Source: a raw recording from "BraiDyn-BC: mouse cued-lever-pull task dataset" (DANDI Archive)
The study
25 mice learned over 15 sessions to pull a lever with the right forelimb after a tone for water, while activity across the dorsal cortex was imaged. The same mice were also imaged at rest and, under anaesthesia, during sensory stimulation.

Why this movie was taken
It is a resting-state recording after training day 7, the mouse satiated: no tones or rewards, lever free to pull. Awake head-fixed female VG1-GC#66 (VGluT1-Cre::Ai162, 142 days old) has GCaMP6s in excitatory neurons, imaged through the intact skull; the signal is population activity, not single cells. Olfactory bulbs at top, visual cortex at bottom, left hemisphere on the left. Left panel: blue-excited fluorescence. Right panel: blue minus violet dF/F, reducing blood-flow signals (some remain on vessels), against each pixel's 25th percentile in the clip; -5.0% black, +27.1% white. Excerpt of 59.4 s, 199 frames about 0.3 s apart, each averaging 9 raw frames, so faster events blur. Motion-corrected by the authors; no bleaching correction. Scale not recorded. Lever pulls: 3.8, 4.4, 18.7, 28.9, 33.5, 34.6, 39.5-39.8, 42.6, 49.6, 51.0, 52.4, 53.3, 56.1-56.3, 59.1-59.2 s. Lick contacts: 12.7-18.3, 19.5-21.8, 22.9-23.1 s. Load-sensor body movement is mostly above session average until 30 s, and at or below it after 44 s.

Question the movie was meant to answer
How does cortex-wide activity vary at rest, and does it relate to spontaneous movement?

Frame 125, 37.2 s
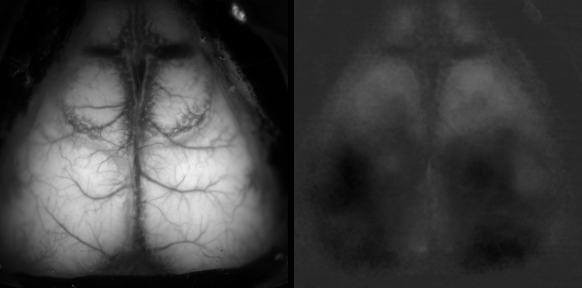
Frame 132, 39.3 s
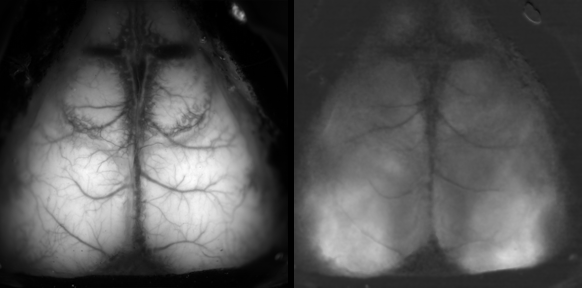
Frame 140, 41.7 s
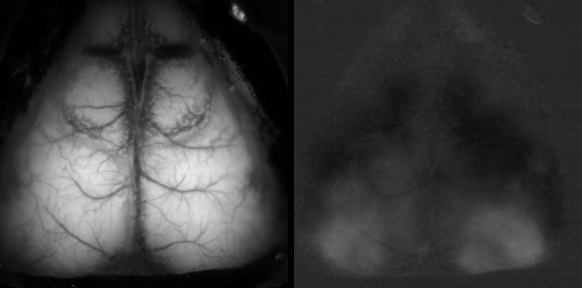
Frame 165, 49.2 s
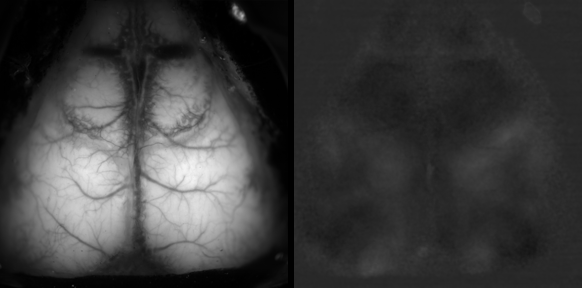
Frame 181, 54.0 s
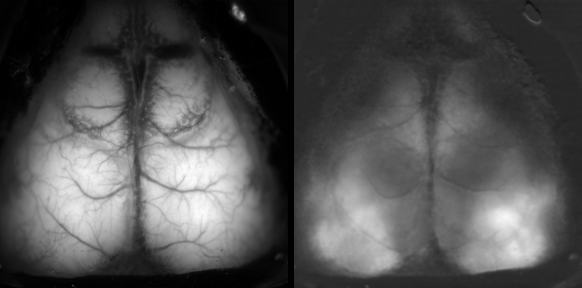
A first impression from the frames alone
A visual, then frontal (with dark visual cortex), then somatosensory sequence recurs, with or without a pull. Seen: visual activation at 41.1-41.4 s is followed by paired frontal activation with visual cortex below baseline (42.3 s), the 42.6 s pull and somatosensory activation (42.9 s). The order repeats at 58.2 s (visual), 58.8-59.1 s (dark visual cores, then frontal with the pull) and 59.4 s (somatosensory). Weaker versions run at 36.6, 37.2-37.8 and 39.0 s, and at 45.3, 47.1 and 48.0 s, the last well before the next logged pull (49.6 s). The notes treat these as separate drives, and early events run in the opposite order (4.2-4.8 s). Inference: in calmer periods cortex may cycle through a stereotyped preparatory sequence in which visual withdrawal accompanies frontal engagement, and a pull is only sometimes released. Few repeats, irregular lags and selection by eye make chance a real alternative.

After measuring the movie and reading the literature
Two visual-then-frontal episodes, but no proven cycle
Twice in one minute of rest, activity at the back of a mouse's brain was followed about a second later by frontal and then body-sense activity and a lever pull, but weak tests on this and five other clips do not show that this order is a fixed cycle.

The decisive tests could not be run: full sessions, unbinned data and face, eye or paw video. Those that could do not support the proposed cycle in this movie, but they are weak.

The first reader saw something real twice. At 41.1-41.4 s visual cortex brightens to 18%; about a second later paired frontal areas brighten while visual cortex is below baseline, the lever is pulled at 42.6 s, and limb cortex follows. From 58.2 s the order starts again with a pull at 59.1 s, and the clip ends during it. Visual and frontal maps match between episodes (0.80, 0.87), the somatosensory one less well (0.50). Both clean episodes have a pull. The weaker versions fail: near 36.6 s frontal activity comes before or with the visual transient, and at 45.3 s the two rise together, the frontal flash coming 1.8 s later.

Counted over main, frontal peaks follow visual peaks 4 times against 8.3 expected, and 3 against 3.4 after 36 s. Two of 11 visual-dominant events lead to a frontal rise with dark visual cortex (p 0.40). Against my reading, six movies pooled give 7 of 44 against 2.9, and one task clip has p 0.04 uncorrected. But frontal rises as such are 21 against 17.7, so darkening after a visual event could make that excess. Eight planted sequences were detected only 32% of the time. A rare sequence is not excluded.

'Visual withdrawal' is also doubtful. Visual cortex is dark before frontal activity rises in both episodes. Decay or undershoot may explain it, though undershoot is not reliably above chance. 'Below baseline' is relative to the clip's 25th percentile and holds in 38% of late frames. Blood-flow subtraction did not make the dips. Averaging 9 raw frames could hide or blur order within 0.3 s but not make a lag of about 1 s; choosing one minute from ten, and two episodes by eye, could make an apparent cycle.

Displacement outside active cortex is raised at visual peaks in 4 of 5 movies tested and at frontal peaks in 5 of 5, including the no-pull flash at 47.1 s. Movement as cause is inferred, and registration bias is possible.

Nearest opened work, PMC12871110, already describes recurring resting motifs linked to movement; the source passages read do not report this sequence. What remains is two similar episodes and a weak hint.

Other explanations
Not mutually exclusive.
1. Rare stereotyped visual-frontal-somatosensory motif (about 15%). For: A and B match in visual and frontal maps; 7 of 44 dark-V follow-ups against 2.9 expected; low power. Against: main p 0.40; F rises themselves 21 of 44 against 17.7; early part of main 1 V-to-F against 4.8; weak versions fail on order. The two main hits are the reader's own picks, so they are not independent.
2. Separate movement, eye or face events close together (favoured mechanism, inferred). For: displacement at both stages. Against: no face, eye or paw video examined; displacement may contain registration bias.
3. Decay or undershoot after the visual event, not frontal-linked withdrawal, makes visual cortex dark (about 60%). For: V is already -2.0 at 42.0 s while F is -0.2, and -4.4 at 58.8 s while F is -0.9; it would also lift the dark-V count without any frontal excess. Against: undershoot after V peaks is not reliably above shift (main 61% against 47%, p 0.12; only other5 p 0.01; other6 50% against 52%); at 47.1 s V is dark 1.8 s after the visual event.
4. Blood-flow subtraction artefact (under 5%). Against: blue-only dips, correlation 0.97 with corrected V. Haemodynamics within blue itself is not excluded by this test.
5. F-to-L movement/reafference order. For: lag asymmetry F before L. Against: peak counts exceed shift only in other5 (p 0.04; main 4 against 6.2, p 0.91).

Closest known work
Nearest opened: PMC12871110, resting wide-field calcium imaging in Shank3 mice; convolutional factorisation gives 17 recurring motifs, including visual bursts and a lateral-to-medial somatosensory/motor wave, some linked to movement about 1 s ahead. Same: recurring cortex-wide patterns around spontaneous movement. Differs: no visual-frontal-somatosensory cycle with visual darkening in the passages read. Left as new: only the two described episodes and an untested hint of an order.
PMC9671502 (opened, passages): activity predicts self-initiated lever pulls 3-5 s ahead; visual cortex decodes latest, which does not favour a visual lead. No such sequence in passages read.
PMC8385384 (opened, passages): flow portraits of wide-field propagation; a method.
PMC12307678 (opened): source data.
PMC3928052 (tried, not in open collection): spontaneous motifs; title only, from a reference list.
PMC10120783 (not opened; abstract): larger secondary motor role in internally driven locomotion transitions.

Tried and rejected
Subtraction artefact: blue-only signal has the dips. Repeated frames: none. Peak triplets and event averages, template order, dark-V F peaks and V-dominant follow-up: no excess in main. Controls: F-to-L peak counts reached p 0.04 only in other5; planted triplets gave 7% (2 or 4), 28% (6) and 32% (8) power. A check returned nothing and was rerun as 34 and 35. Motion was not estimated in other5. Not run: pooled shift test, split by movement level in other clips, unbinned 30 Hz data, full 10-minute sessions, videos.

